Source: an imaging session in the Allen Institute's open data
# Fast gratings quiet most inhibitory neurons in one mouse's visual cortex

A stronger stimulus might be expected to recruit more inhibitory neurons. In this patch of mouse primary visual cortex it recruited fewer. A faint, slow grating excited 83% of the interneurons, chiefly while the mouse ran, and a strong, fast one suppressed 83%. In the still mouse, most cells were more active in front of a blank screen than during a stream of high-contrast motion.

Two small groups stood apart. One, mostly deep, was driven harder as gratings became stronger and faster. The other, mostly near the surface, was most active at rest, and took 15 to 20 seconds to get halfway to its new level when the mouse started or stopped running.

## The circuit and the experiment

Cortical inhibition comes from several families of neurons. Parvalbumin (PV) cells inhibit the cell bodies of excitatory neurons, and somatostatin (SST) cells inhibit their dendrites. VIP cells and SST cells inhibit each other. Neurogliaform cells, common in layer 1, spread a slower and more diffuse inhibition. Because interneurons inhibit one another and draw much of their drive from the excitatory cells they restrain, their response to a stimulus is a property of the whole network.

Here a 15-week-old male mouse expressed the calcium indicator jGCaMP8s in inhibitory neurons of all families. Eight planes, each 400 µm wide and 46 to 318 µm deep, were imaged about 9.5 times a second for 63 minutes. They span roughly layer 1 to the lower edge of layer 2/3 and held 549 cells, counting those seen in more than one plane only once. Cell types are unknown, so every family name attached to these cells below is a guess.

The mouse had no task. It saw 1,094 coarse gratings (0.04 cycles per degree) drifting in eight directions, each for 2 seconds with 1 second of grey between. One block varied contrast from 5% to 80% at a drift rate of 1 Hz. The next varied drift rate from 1 to 15 Hz at 80% contrast. After six minutes of grey, both blocks were repeated. "Fast" means 4 to 15 Hz. The mouse ran for 43% of the time, but unevenly: on 68% of trials in the contrast blocks and 30% in the drift-rate blocks.

The stored stimulus times ran 20 seconds early and were shifted accordingly. The gratings were listed only by number, so their contrasts, rates and directions are inferred from the protocol and the responses. Activity is given as fractional fluorescence change (ΔF/F). A response is the change from just before a grating to its last 1.5 seconds, and "excited" or "suppressed" means that change was statistically reliable.

## 1. Fast gratings suppress five interneurons in six

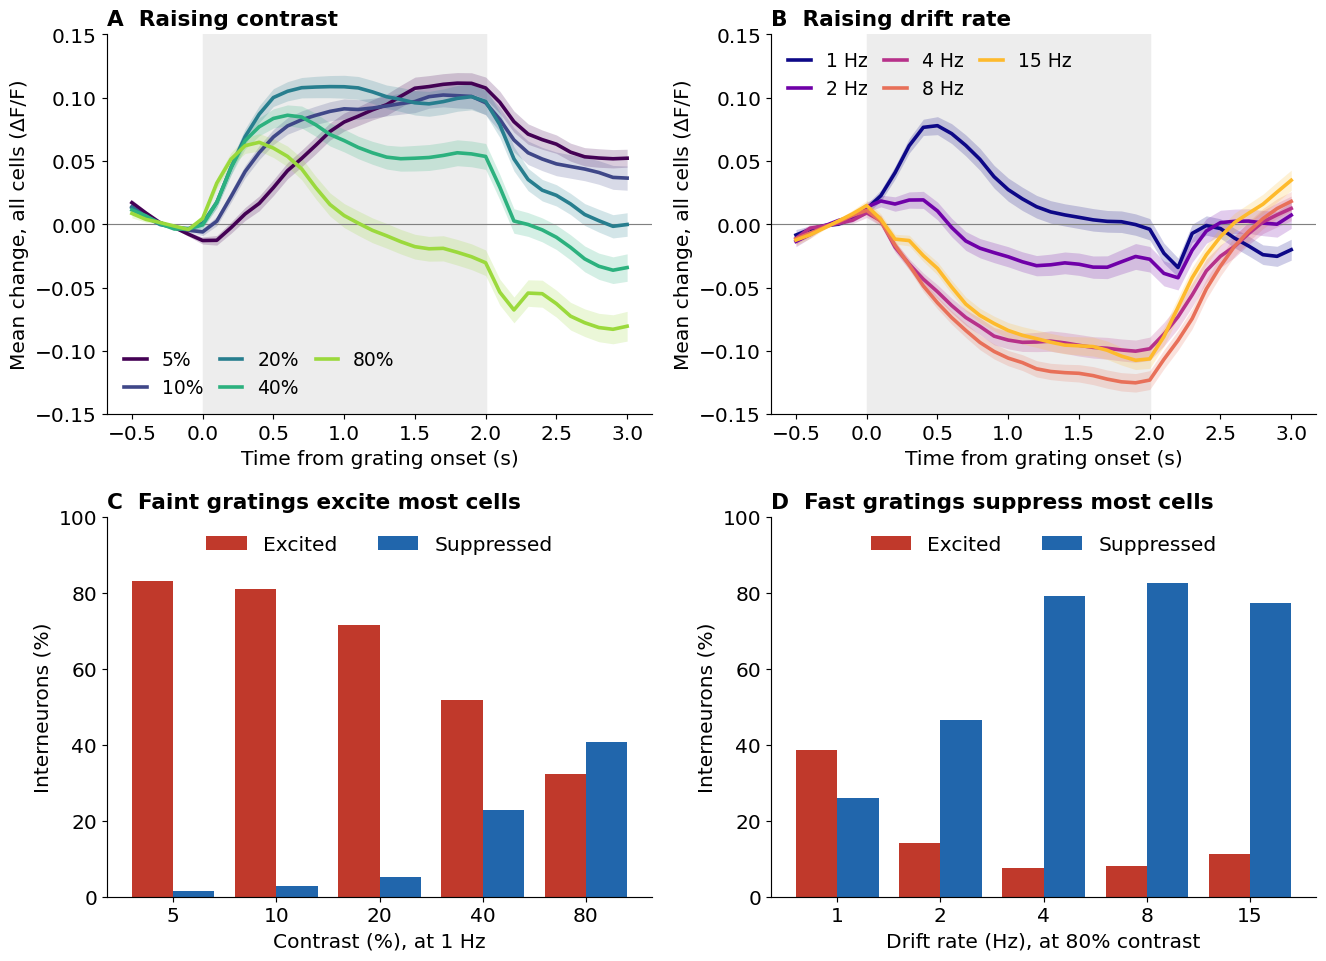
The upper panels show the average cell, with the grating period shaded. At 80% contrast, the suppressed fraction rose from 26% at 1 Hz to 46% at 2 Hz and 79% at 4 Hz, and stayed near there up to 15 Hz (B, D). Across all fast gratings, 455 of the 549 cells were suppressed. I call these the majority. They included 91% of the cells in the upper four planes and 75% of those at 200 µm or deeper. Their fluorescence fell halfway in about 0.6 seconds. The second of grey between gratings allowed only partial recovery: when the next grating was omitted, activity kept climbing for about two seconds more.

Running does not explain this. The average response was −0.10 when the mouse was still and −0.08 when it ran, with 87% and 68% of cells suppressed, whereas omitting a grating in the same blocks gave +0.04. Nor does the glow from surrounding axons and dendrites, the neuropil: 514 cells were suppressed with no correction for it, and 416 with all of it subtracted. Of 448 cells suppressed in the first drift-rate block, 441 fell again in the second.

High-contrast gratings are known to suppress VIP cells (Millman et al., 2020), but VIP cells are far too few to account for three quarters of the deeper interneurons. PV cells are probably included. That would be unexpected, since responsive PV and SST cells were almost all excited in a study using finer, half-second, 2 Hz gratings (Bugeon et al., 2022). The stimuli may explain the difference: here too, slow gratings raised activity during their first half-second.

One possible mechanism is a loss of shared excitation. In model networks where inhibition stabilizes strong recurrent excitation, a large stimulus can lower excitatory and inhibitory activity together (Obeid and Miller, 2025). That work concerns stimulus size rather than speed, and excitatory cells were not recorded here, so this is an interpretation.

## 2. Faint gratings recruit the population slowly and broadly during running

A 5% grating excited 83% of cells and suppressed 1%. At 80% contrast and the same slow drift, 32% were excited and 41% suppressed (C above). Compared directly, 62% of cells responded more to the faintest grating and 17% more to the strongest. Preference for the strongest was most common in the deepest plane, at 36%.

Contrast changed the shape of the response (A above). At 5%, activity climbed throughout the grating and took 0.7 seconds to reach half its peak. At 20% it took about 0.25 seconds. At 80% it peaked at 0.4 seconds and then sank below its starting level. Strong gratings thus seem to trigger quick excitation followed by a slower suppression that faint ones escape.

The 5% grating excited 82% of cells during running but 22% in the still mouse, which gave only a third as many trials. Part of the rise was also recovery from the preceding grating. When that grating had been faint too, the response remained in the running mouse (+0.08, 38 trials) but was undetectable in the still mouse (+0.01, only 8 trials). Broad recruitment by faint stimuli is therefore secure only during running.

Millman and colleagues found that VIP cells prefer faint front-to-back motion, which running enhances. A mild version appeared across this mixed population: during running, the direction inferred to be front-to-back gave 0.15 at 5–10% contrast, against 0.09 for the others. In their model, VIP cells restrain SST cells and so amplify weak inputs. Such amplification could carry most other interneurons up with it.

## 3. A deep minority does the opposite, but may not be the brake

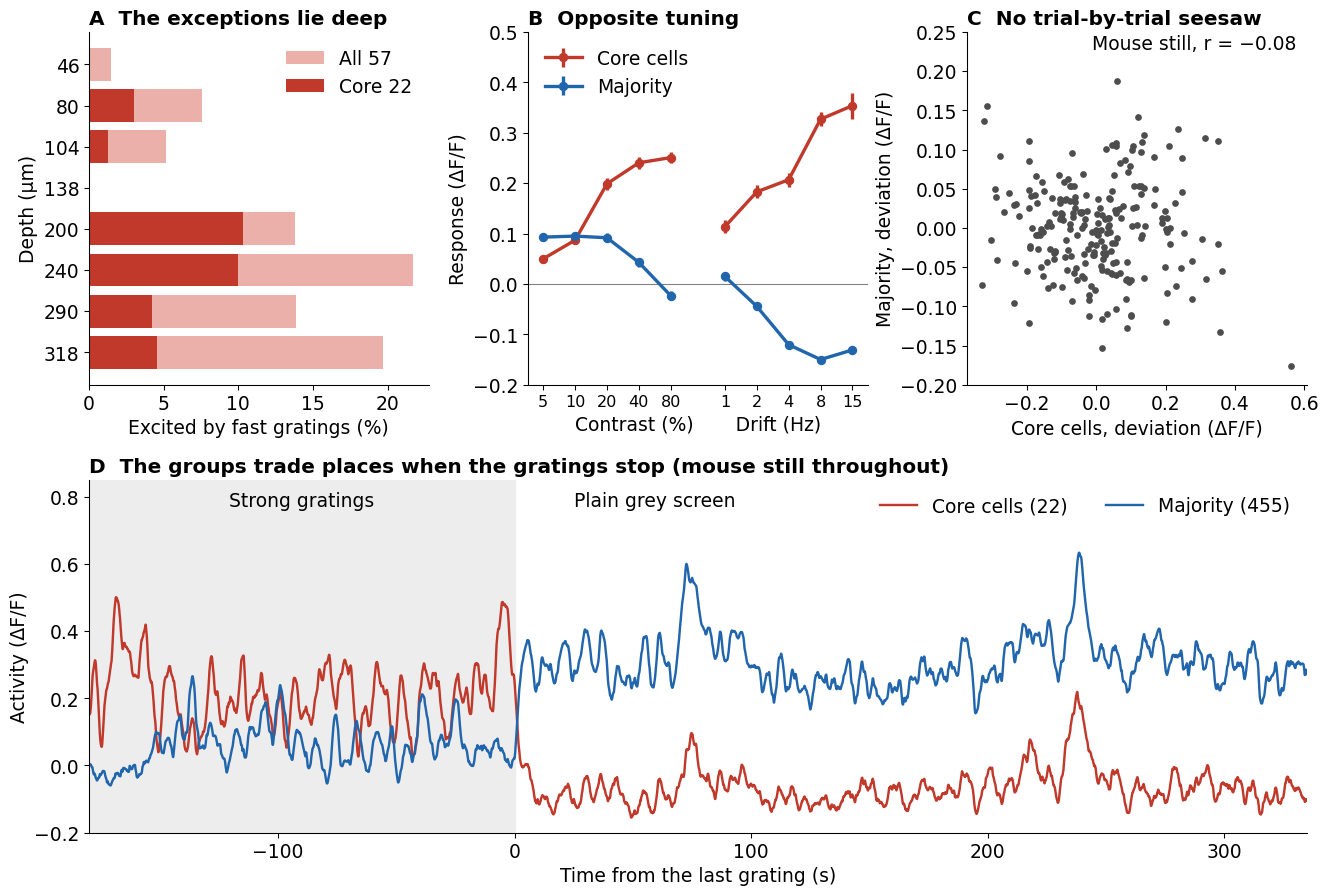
Fast gratings excited 57 cells, 10% of the population. They made up 17% of cells at 200 µm or deeper and 4% of those above (A). Some may owe their apparent rise to the correction for neuropil, which dimmed at the same moment. But 22 brightened even without correction. I call these the core cells, and 19 of them lay deep.

Core cells mirrored the majority (B). Their response grew from 0.05 at the lowest contrast to 0.25 at the highest. In the drift-rate blocks it grew from 0.11 at 1 Hz to 0.35 at 15 Hz, and cells picked from one block showed the same climb in the other. (The 0.25 and the 0.11 come from the same grating, but the blocks differed in running and in activity left over from the previous grating.) Running more than doubled their 15 Hz response, from 0.24 to 0.59. Their depth, appetite for contrast and enhancement by running all resemble SST cells in other work (Millman et al., 2020; Bugeon et al., 2022).

It is tempting to conclude that these cells silence the rest. Across the ten stimulus conditions the two groups were strongly opposed (correlation −0.76), as their definitions partly ensure. Core cells also reached half their response about 0.2 seconds before the majority did, although calcium signals rise faster than they fall.

Single trials give that conclusion little support. When core cells responded unusually strongly to a given fast grating, the majority was no more suppressed than usual (C). The correlation was −0.08 over 229 still trials and +0.18 over 87 running trials. A weak seesaw could be hidden, because the still value ranged from about +0.5 with no neuropil subtracted to −0.2 with all of it subtracted.

Core cells did fluctuate with each other. Pairs correlated at about 0.4 in the still mouse, and at 0.37 even when more than 250 µm apart, against −0.02 between a core cell and a majority cell. The 22 most reliably suppressed deep cells were just as tightly linked among themselves, at 0.45. The deeper planes thus seem to hold at least two scattered ensembles, perhaps with different inputs. Core cells might still inhibit the majority, if shared excitation masks the effect, but this session shows no clear sign of it.

## 4. A blank screen releases the majority for minutes

The long grey period made a natural test, because the mouse was still before it and for nearly all of it (D above). Within five seconds of the last grating, the majority rose from 0.07 to 0.31. It stayed near that level for more than five minutes. Core cells fell from 0.21 to about −0.07 and stayed down.

In all, 81% of cells became more active, while 21 of the 22 core cells became less so. The population's step, 0.20, was three quarters the size of the effect of running. The cells that rose most were those that fast gratings suppressed most in the final block, some 20 minutes later (rank correlation −0.68).

There was only one such transition, and a change of arousal cannot be excluded. But arousal seems to move the groups together: running raised both, as did two spontaneous surges during the grey period. The lasting step suggests that the majority's high activity is the circuit's resting condition, and that strong gratings had been holding it down. A rebound from inhibition should have faded.

## 5. Superficial "rest cells" follow running with a long delay

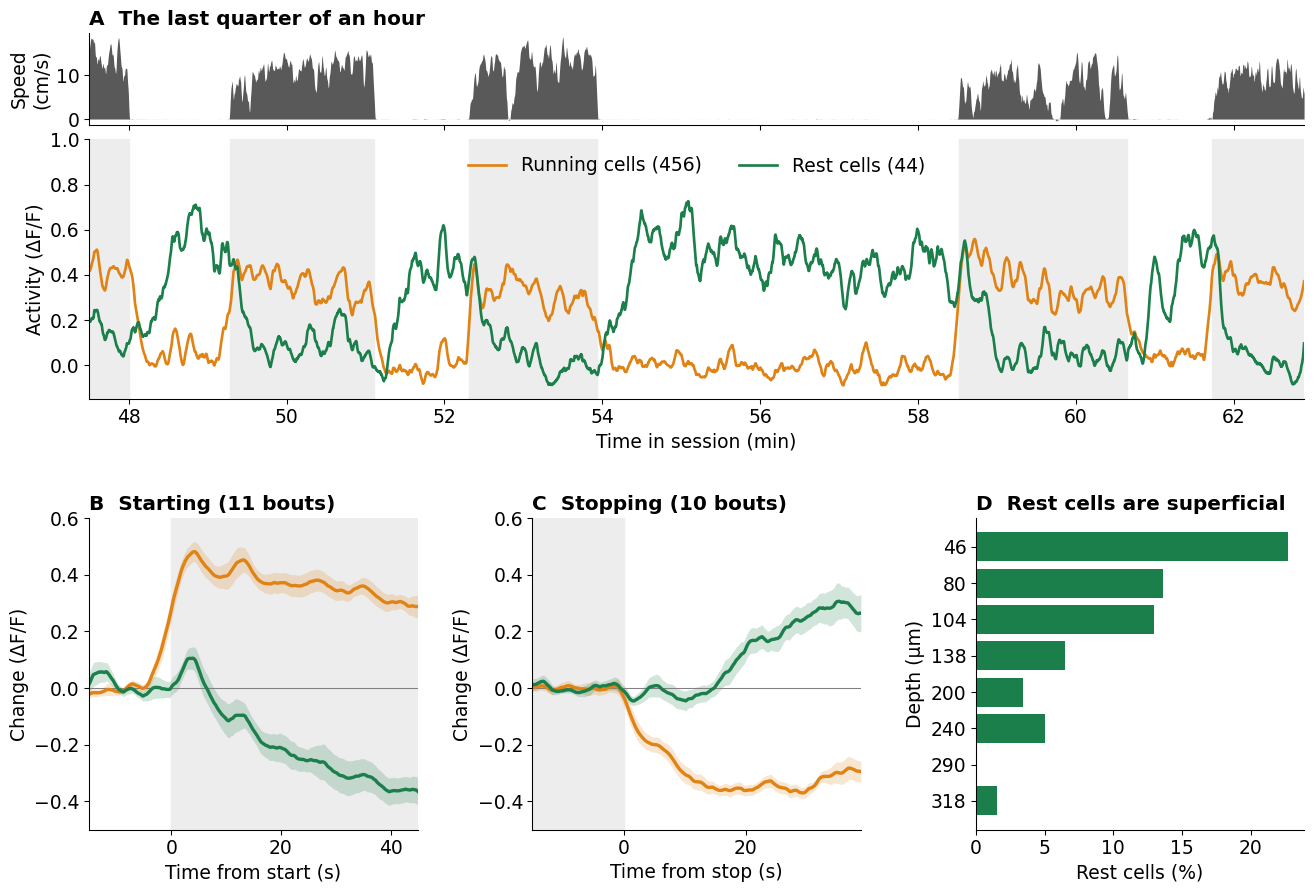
Running, shaded in the figure, raised activity in 456 cells (83%), as is common for cortical interneurons. These cells rose promptly with the first twitches of the wheel, and were halfway up about a second before steady running began. After a stop they were halfway down in 3 to 4 seconds and took 10 to 15 seconds to settle.

Another 44 cells (8%) were less active during running. These rest cells formed 23% of the shallowest plane, 14% of the upper four planes together and 2% of the lower four (D). Nearly all of them, 42, were also suppressed by fast gratings.

Their timing was the surprise. When a run began they held their level or rose briefly, then declined, reaching half their fall after 16 seconds (95% interval 9 to 21). After the mouse stopped, they stayed low for about 15 seconds and reached half their recovery at 20 seconds (18 to 25). They fell in 10 of 11 long runs and recovered after all 10 stops (B, C). Their recovery thus began only as the running cells finished settling.

Slow dimming could come from dilating blood vessels or tissue moving out of focus. But half a minute into a run, the rest cells' uncorrected fluorescence had fallen by 11% while the neuropil around them had brightened by 3%. About 70% of them were dimmer during running even without neuropil correction; the others are less certain. For 35 of the 44, the nearest other kind of cell, typically 28 µm away, was excited by running. Of 16 rest cells visible in more than one plane, 13 dimmed in a second plane too. And 26 cells picked from the first half of the session all kept their preference, and as a group the same delays, in the second.

Certain neurogliaform and layer 1 VIP subtypes are known to favour quiet states (Bugeon et al., 2022), which makes them candidates. Lingering inhibition from the running cells could delay their recovery, but would not easily explain their slow fall, which continued long after the running cells had peaked. My guess is that a neuromodulator or peptide builds up during running and clears slowly. The decline may also need visual input: almost all running occurred during gratings, and when the session's last grating ended the rest cells rose within seconds although the mouse was running.

## 6. Running changes how cells treat the fastest motion and the end of a grating

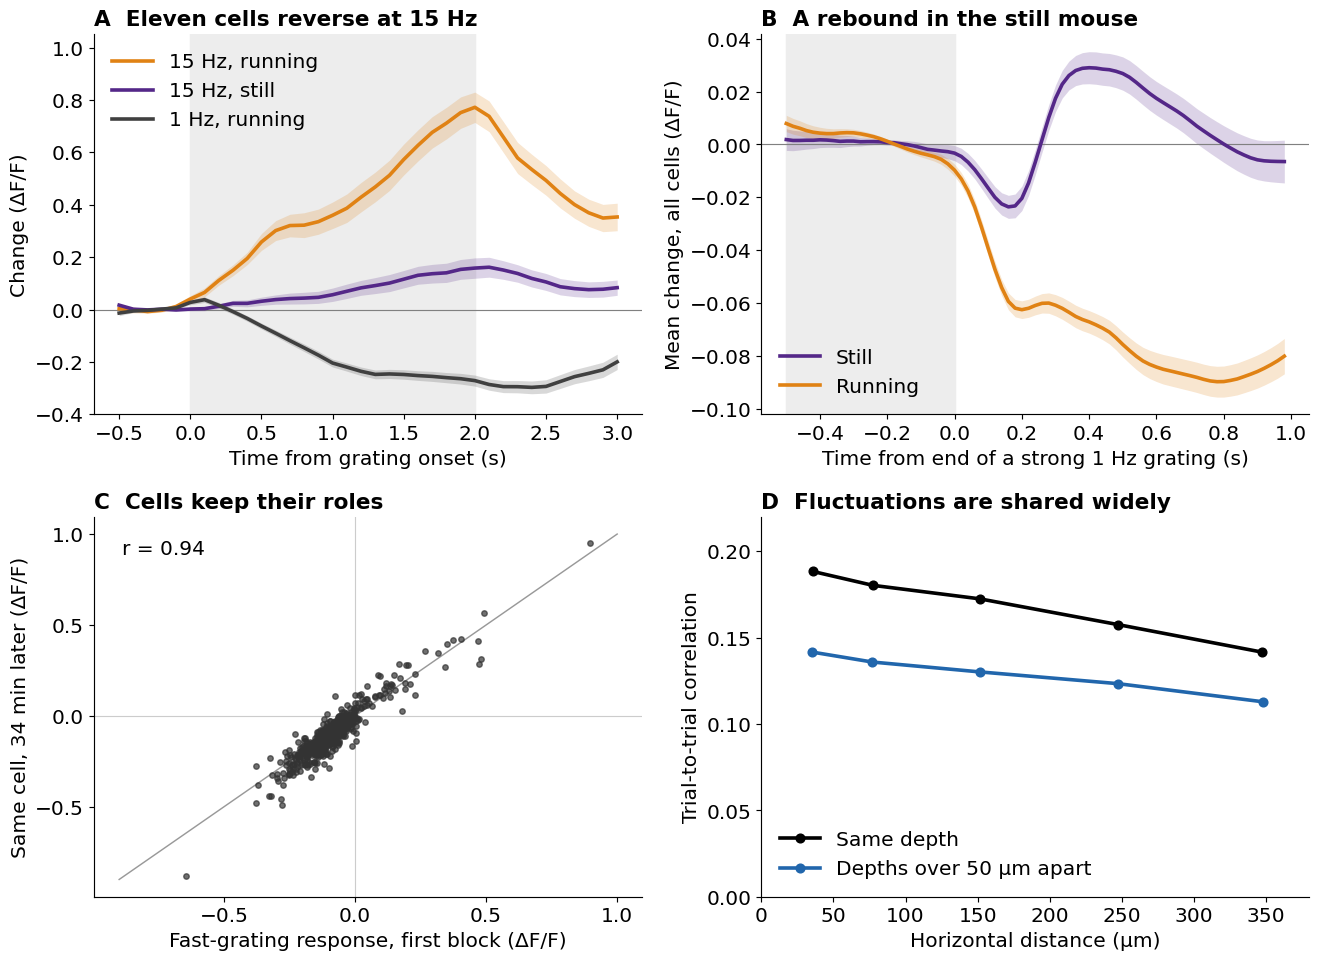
Eleven cells, two of them core cells, reversed their response with drift rate (A). While the mouse ran, a strong 1 Hz grating suppressed them (−0.21), but the same grating at 15 Hz drove them strongly (+0.49), with activity still climbing when it ended. In the still mouse the 15 Hz response was only +0.09. Cells picked for this pattern on half the trials nearly all kept it on the other half.

Running raised the overall activity of these cells more than twice as much as the average cell's. Six of the eleven lay at 80 to 104 µm, and these may be VIP cells that escape suppression when motion is too fast for the cells that normally inhibit them. The core cells are poor candidates for that inhibition, since they responded best at 15 Hz during running.

The end of a grating revealed a broader state difference (B). When a strong 1 Hz grating vanished in front of the still mouse, the population dipped for about 0.2 seconds and then rebounded to a peak at 0.4 seconds. The upswing appeared on 77% of 111 still trials and was reliable in 60% of cells, and the wheel did not move. It was twice as large in the top two planes as in the bottom two, though only once neuropil was subtracted.

During running, fluorescence swung up on only 27% of 99 trials, and on average it dropped and stayed down. But its fall halted abruptly at 0.2 seconds, and firing estimated from the calcium signal dipped and came back in both states. The difference lay in the overshoot. In the running mouse, estimated firing merely regained its level during the grating, whereas in the still mouse it briefly reached nearly twice that level.

Voltage imaging has shown 3–7 Hz waves in both PV and excitatory cells when a grating ends, probably involving the thalamus (Haziza et al., 2025). The dip and overshoot may be the first cycle of such a wave, but imaging here was too slow to resolve the rhythm itself.

## 7. Roles are stable and intermingled

Across cells, responses to fast gratings correlated at 0.94 between blocks 34 minutes apart (C above). Preference for high over low contrast correlated at 0.89, and the effect of running at 0.82 between session halves.

Preferred direction was looser. Direction mattered to 72% of cells at contrasts of 20% and above. Of 237 cells tuned in the first block, 51% had exactly the same best direction in the repeat, where chance is 12.5%, and another 17% kept the axis but reversed the direction. With few trials per direction, much of that change may be noise.

Neighbours were no more alike in contrast and drift-rate tuning than distant cells: similarity was 0.48 within 100 µm and 0.50 beyond 200 µm. Direction tuning showed little if any clustering. Even depth, which sorted the two minorities, explained only about 4% of the variation among cells in their response to fast gratings.

Trial-to-trial fluctuations were shared widely, with correlations falling only from 0.19 within 50 µm to 0.14 beyond 300 µm (D). They were about a quarter lower between well-separated depths. Residual neuropil could contribute to both gradients. The pattern fits intermingled cell types receiving a common drive that spans the whole field.

## What this suggests about inhibition

In this one mouse, strong visual input shifted the balance among interneurons. A blank screen or faint pattern left a broad population working at every depth. Strong, fast motion turned most of it down and favoured a small, mostly deep ensemble. Running raised both groups within seconds, so that even under fast gratings the majority stood at 0.21 in the running mouse, against about zero in the still one. Meanwhile a superficial group reflected what the animal had been doing over the past tens of seconds.

Calcium in cell bodies does not measure the inhibition that excitatory cells receive, and a few strongly driven cells could deliver a great deal. Whether total inhibition falls during fast motion, or only changes its source, remains open.

